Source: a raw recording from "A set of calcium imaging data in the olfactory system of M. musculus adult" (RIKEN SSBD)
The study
The authors use in vivo two-photon GCaMP imaging in adult mice to compare activity during nasal airflow and during odors at several dilutions, at several levels of the olfactory system, from sensory neurons to mitral/tufted cells.

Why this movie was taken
It is one trial of a series that also includes trials with increased nasal airflow. Here the odor is amyl acetate 1:2000 (inferred from the file label), under artificial sniffing, one cycle per 0.6 s (inferred). The field is olfactory bulb glomeruli, with signal thought to come from mitral/tufted cell dendrites (inferred; GCaMP variant not recorded). Both panels show the same 417 x 24 µm strip. Top: gray fluorescence, lightly smoothed. Bottom: blurred dF/F against the mean of 36-41 s (black no change; red +30%, yellow +80%, white +150% or more; blue -25%, cyan -50%). Each of 267 frames averages 3 scans, 0.105 s apart, covering 36.0-63.9 s of a 70 s recording. Stimulus and breathing times are not recorded; onset at about 43 s is inferred from sampled trials of the series, and offset is unknown. There is no motion or bleaching correction, so drift or focus shifts may appear as dF/F changes. The trial was not chosen for what it shows and may be uneventful.

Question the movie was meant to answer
Does glomerular calcium signal change during the odor trial and, if so, where in the strip, when, in which direction, and in step with sniffing or not?

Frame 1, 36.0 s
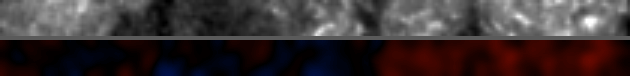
The strip crosses several olfactory bulb glomeruli, the neuropil balls where axons of sensory neurons sharing one odorant receptor excite the apical dendrites of mitral and tufted cells. Those cells carry the output to cortex, while periglomerular and short-axon cells inhibit the terminals and dendrites. GCaMP, probably in mitral/tufted tufts, reports calcium entering with spikes and synaptic input. Each inhalation delivers odor and also air pressure, and in other work sensory neurons respond to airflow itself [PMC8007577], so glomeruli can follow sniffing without odor. The trial asks how amyl acetate changes that activity, whether by excitation, inhibition or altered coupling to the 0.6 s cycle.

At this moment, probably before odor, the glomeruli are not uniform. Textured neuropil patches roughly 50–90 µm wide, separated by dark gaps that are probably periglomerular cell bodies or vessels, fit neighbouring glomeruli. The two at one end sit modestly above their own baseline mean, by about 7–8% averaged over each tuft, whereas the rest hover around zero. The rise stops near a dark gap, which favours glomerulus-specific activity over a focus shift. It could be the calcium peak of one airflow-driven sniff or a spontaneous burst; one frame cannot separate these.

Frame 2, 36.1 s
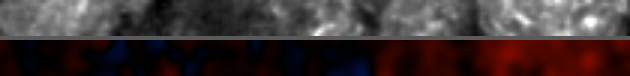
The two glomeruli at the active end stay above their baseline mean. The outermost edges up from about 8% to 10% dF/F, while its neighbour eases from about 7% to 5%. The rest of the strip still scatters around zero. Texture stays in place, so sideways drift is unlikely, though a small focus change is not excluded.

If these steps of about 2% are real, calcium is still accumulating in the outermost tuft, as it would if its mitral/tufted dendrites were still receiving sensory drive or had just fired and GCaMP was lagging, while the neighbour has already passed its peak. The neighbour may have different receptor input, timing or periglomerular inhibition. But the steps are close to frame-to-frame flicker, and 0.1 s is only a sixth of a sniff cycle. A fall and renewed rise about 0.6 s apart would favour airflow-driven activity; a slow decline would favour a spontaneous burst or drift.

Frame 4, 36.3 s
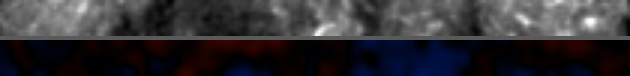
The two active glomeruli are now losing calcium, and they do so one after the other. The inner one leads, dropping to its baseline mean within one frame and then about 5% below it. The outermost still holds a weakened rise of about 6% at that first step and reaches baseline only by 36.3 s. The bright dendritic texture stays in place and the rest of the strip only flickers, so a sideways shift is unlikely.

A fall within about 0.2 s argues against the slow drift considered earlier. It fits mitral/tufted tufts whose drive has stopped, with calcium being cleared and GCaMP unbinding, probably between inhalations. The lag could reflect different receptor input or periglomerular inhibition arriving earlier in the inner glomerulus. Its dip need not mean active suppression: the baseline averages peaks and troughs, so a rhythmic glomerulus must fall below it. A renewed rise near 36.6–36.7 s would support sniff coupling.

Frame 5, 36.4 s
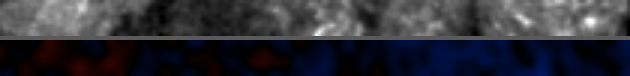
The outermost glomerulus has now joined its inner neighbour just below baseline, so both active tufts sit in a shared calcium trough. Its signal goes from about 1% above to about 3% below its mean in one frame, while the inner one stays about 4% low. The bright dendrites keep their positions and the dip covers both glomeruli, including the dark gap between them, so a slight focus change or out-of-focus neuropil signal could contribute.

The trough comes about 0.3 s after the outermost tuft's high point, half a 0.6 s cycle. That is the timing expected if mitral/tufted dendrites are driven on each inhalation and clear calcium in between, with the inner glomerulus running up to a frame ahead. One fall is not yet a rhythm, so the renewed rise remains the test.

The glomerulus at the opposite end stays within about 1% of its mean, so it shows no sniff-related change here.

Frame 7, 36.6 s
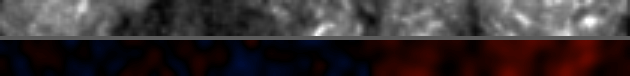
The two active glomeruli are taking up calcium again. Both climb from their shared trough to above baseline in about 0.2 s, the outermost to about 7% and its inner neighbour to about 4%. At 36.5 s the rise is still patchy in both, so the inner tuft's earlier lead in falling does not clearly reappear here.

This is the renewed rise the earlier notes were waiting for. It comes about 0.5–0.6 s after the first high phase, which fits mitral/tufted dendrites driven once per artificial sniff. Before the likely odor onset, that drive is probably airflow acting on sensory neurons, although one repeat does not prove locking. The rise again stops near the dark gap beside the next glomerulus, and dendritic texture stays in place. That favours input specific to these glomeruli over focus change, though rhythmic tissue movement could still contribute.

The opposite end still shows only flicker around its mean.

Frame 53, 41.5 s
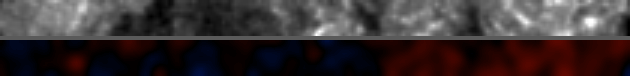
The two active glomeruli are still cycling as they were five seconds ago, about eight sniffs later. Their tuft-averaged swing remains roughly 5–8% either side of the mean, so neither sensory adaptation nor slow drift has visibly changed them. High phases at 40.8 and 41.5 s fit the 0.6 s cycle, which has run through the whole interval and strengthens the case for mitral/tufted tufts driven by each sniff, probably through airflow-sensitive input because odor is not expected until about 43 s.

The inner glomerulus leads in both directions: it is already about 6% below baseline at 41.0 s while its neighbour is near zero, and recovers first at 41.2–41.3 s. Over many sniffs this lead is small, about 0.05 s or half a frame. A simple focus shift should move both together, so the lag favours different receptor input or inhibition, though uneven tissue motion remains possible.

The next glomerulus inward is irregular. It reaches 4–6% in occasional sniffs, including 39.9 and 41.0 s, probably as small spontaneous or loosely sniff-coupled bursts.

At the opposite end, one stretch of a bright dendrite-like process has begun to brighten from about 40.6 s. It is isolated and starts before the expected odor, so it may be a local tissue shift or activity in a single process.

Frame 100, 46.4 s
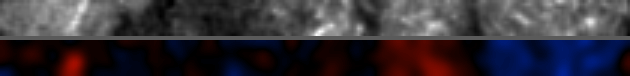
Odor, if it began near 43 s as expected, has split the two glomeruli that followed each sniff together and recruited others. The outermost is affected first: it misses its rise at about 43.3 s and sinks to about 13% below baseline at 43.7 s. From 43.9 s the inner neighbour surges to about 20% and the third glomerulus to 14–16% in two bursts up to 44.7 s, while the outermost briefly recovers to 4–5%. It then loses its high phase, running from −2% at 45.8 s to −12% at 46.1 s. The early skipped rise suggests suppression of mitral/tufted drive, perhaps by lateral inhibition through short-axon and periglomerular cells, or reduced sensory input. Suppression beside excitation has been seen in other mitral/tufted glomeruli and can be modelled with interglomerular inhibition [PMC11908152].

The inner neighbour settles to peaks of 11–14% with troughs near baseline, so amyl acetate may be adding excitation to its airflow input.

The glomerulus at the opposite end, silent before, now pulses by about 7–8% once per sniff from about 44.1 s. Its peaks fall near the inner tuft's troughs, as at 46.0 s, half a cycle away. This new rhythm fits odor input arriving later in the cycle than airflow drive, and sniff-linked motion would have shown before odor too. The bright process there had been brightening since before 43 s, so that spot is at least partly a separate, possibly structural, change.

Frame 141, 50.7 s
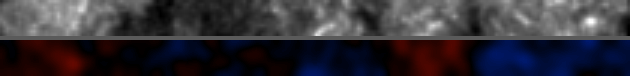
The neighbouring glomeruli keep their split about seven sniffs later, so the change is sustained rather than a brief onset response. The inner tuft swings from about 3% below baseline at 50.2 s to about 20% above it at 50.5 s, then fades. Its peaks vary from sniff to sniff, from 7% to 20%, but mostly exceed the pre-odor ones while its troughs return to baseline or below. That suggests stronger drive per sniff rather than steady calcium build-up, with no steady adaptation evident.

The outermost tuft still follows the sniff, but from a lowered level: about 10% below baseline at 50.2–50.3 s, near zero at 50.5–50.6 s, then down again. Inhibition or weaker sensory input, perhaps odor-evoked, has therefore probably lowered its activity without uncoupling it. Its dendritic texture is preserved while nearly the whole tuft dims, which fits a calcium change better than a sideways shift, though not excluding slow focus change.

The third glomerulus fires another isolated burst, to about 13% at 48.9 s, just after a strong peak in its neighbour, and is quiet in most sniffs around it.

At the opposite end, the tuft keeps pulsing to 6–9% on most sniffs, out of phase with the inner tuft: about 6% at 50.2 s, 2% at 50.6 s and 7% at 50.8 s. It covers the neuropil beyond the bright process, so it is rhythmic excitation, probably by odor, rather than spread of the earlier spot.

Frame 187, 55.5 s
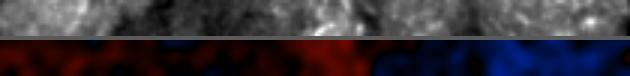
The third glomerulus, on the inner side of the excited one, produces another isolated calcium transient, one of several in this trial. Its tuft goes from baseline at 54.9–55.1 s to about 12% above at 55.3–55.4 s, starting beside the dark gap and then filling the neuropil. It is still raised at 55.5 s, although it was not at the matching sniff phase at 54.9 s. A similar burst of about 10% occurred at 52.5 s, and the largest came near 44 s. These look like bursts in some sniffs rather than a fixed response to each, perhaps mitral/tufted firing escaping periglomerular inhibition. Dendritic texture stays in place, which argues against gross movement.

Its excited neighbour remains strongly driven for most of this interval, reaching about 18% at 54.0 s and 14% at 54.7 s, but only 7% in the sniff at 55.2–55.3 s. One weak sniff may be variation, adaptation or falling odor. The outermost tuft remains lowered but sniff-locked, its peaks reaching only zero to 2% above baseline, including at 55.3 s.

At the opposite end, the sniff-locked pulses continue at 7–8%, with the last full peak at 55.0 s and near baseline at 55.4 s, still opposite to the inner tuft. After about 11 s they show no clear adaptation.

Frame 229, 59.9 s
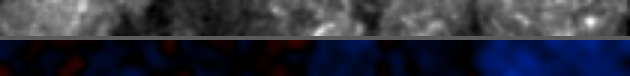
The odor-period excitation has ended, while reduced activity persists. The glomerulus at the opposite end gives its last small pulse, about 5%, at 55.6 s and is back at its pre-odor level by about 56.5 s. This switch-off, about 12 s after its onset, is probably the end of odor, although no stimulus time is recorded.

The inner tuft drops to about 10% below baseline at 56.8 s in the same period, rallies to 7–11% in two sniffs at 57.1 and 57.6 s, and now cycles only from about 1% above at 59.4 s to 7% below at 59.7 s. Its drive per sniff has returned to near or below the pre-odor level, perhaps with some after-inhibition.

The outermost tuft still follows each sniff, slightly later, from about 4% below baseline at 59.5 s to 14% below at 59.8 s. It sits lower than during the presumed odor, so its depression has outlasted its neighbour's excitation, as slow inhibition or depressed sensory input might do. Slow focus drift or dye loss confined to this region remains possible.

The third glomerulus makes no further bursts and sits about 3–5% low without clear sniff coupling, probably after-inhibition or slow decline.

The opposite end's small spot lingers at about 3%, unlike the tuft around it, which supports a local change in that process.

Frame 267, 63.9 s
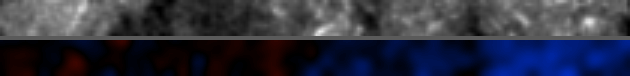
The glomerulus excited earlier has regained roughly its pre-odor sniff response, while the outermost one stays depressed about 20 s after the presumed odor onset. The inner tuft weakens further at about 60.5–61 s, then cycles again, with a peak near 7% at 61.3 s. In the last sniff it climbs from about 8% below baseline at 63.4 s to 4% above at 63.7 s, then falls below baseline by 63.9 s. That swing is close to the pre-odor one, on a slightly lower level. Its weak cycling near 59.4–61 s was therefore temporary, probably after-inhibition or receptor adaptation that has since relaxed.

The outermost tuft still follows each sniff, from about 14% below baseline at 63.4 s to 6% below at 63.7 s. It briefly touched baseline at 60.6 s but has otherwise stayed low, with a swing about two thirds of its pre-odor size. Airflow drive thus probably still reaches it, on a lowered calcium level. Slow inhibition or less tonic input could explain this, but so could local focus drift or bleaching.

The third glomerulus dips to about 8% below baseline at 61.5 s and recovers to 1–3% low, without clear sniff modulation. The opposite end's tuft remains at baseline with no pulses. Its small spot persists at about 3%, consistent with a local tissue shift.

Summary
In each glomerulus, sensory axons sharing one receptor excite mitral/tufted dendrites, while local interneurons restrain both. From 36.0 to about 43 s, before the expected odor, two neighbouring glomeruli rose and fell about 5–8% around their means once per 0.6 s sniff, which fits airflow-driven input. The glomerulus at the opposite end was silent.

After about 43 s they diverged. The outermost missed a rise and fell to −13% at 43.7 s, briefly recovered to 4–5%, then from about 45 s stayed mostly between 2% above and 15% below baseline, still sniff-locked. Its inner neighbour surged to 20% at 44.0 s and kept peaks of 7–20% per sniff until about 55 s, with troughs near baseline. The third fired irregular bursts of 10–16% near 44–45, 48.9, 52.5 and 55.4 s. The opposite end pulsed by 6–9% on most sniffs from 44.1 to about 55.6 s, then stopped. Odor probably excited this glomerulus, added drive to the inner one and reduced activity in the outermost, through inhibition or weaker sensory input. Values are averages over each tuft and underestimate true dF/F, because detector offset remains in the baseline.

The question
Answered for where, when and direction; cause remains inferred. Calcium changes differently by glomerulus. The opposite end rises for about 12 s (44.1–55.6 s), sniff-locked only then. The inner tuft rises on most sniffs over the same period and follows sniffing before, during and after. The outermost falls from about 43.2 s and stays low to 63.9 s, also sniff-locked throughout. The third bursts without reliable locking. In one increased-airflow trial of the same field, the inner and outermost tufts rose strongly together from about 43.4 s, the opposite end did not respond, and the responses ended near 56 s. This supports odor rather than airflow as the cause at the opposite end and in the outermost tuft's fall. Stimulus times, a blank trial and repeats are missing, and one trial of each cannot exclude variability.

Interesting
1. The glomerulus at the opposite end pulses half a sniff cycle away from the inner tuft, about 0.3 s. Odor transport and receptor signalling may deliver drive later than air pressure does, or different inhibition may set its phase. Fairly sure of the pattern, which is absent before and after the presumed odor; unsure of the cause. Test with faster imaging, recorded airflow and an odor sensor at the nostril.

2. The outermost glomerulus keeps its sniff rhythm on a lowered level, so tonic and sniff-locked drive may be controlled separately, for instance by lateral inhibition. Its early skipped rise and preserved texture favour a physiological change at onset. Its late low level is less certain: it also fell below baseline after the airflow trial, so after-effects, focus drift or local bleaching may contribute. Test with a structural red marker, blank trials and GABA receptor blockers.

3. The third glomerulus fires isolated bursts, largest near 44–45 s and repeated at about 4 s intervals later. Smaller bursts also occur before odor and in the airflow trial, so odor may enhance spontaneous bursting rather than cause it. Low confidence. Test with repeated trials and by silencing periglomerular or short-axon cells.

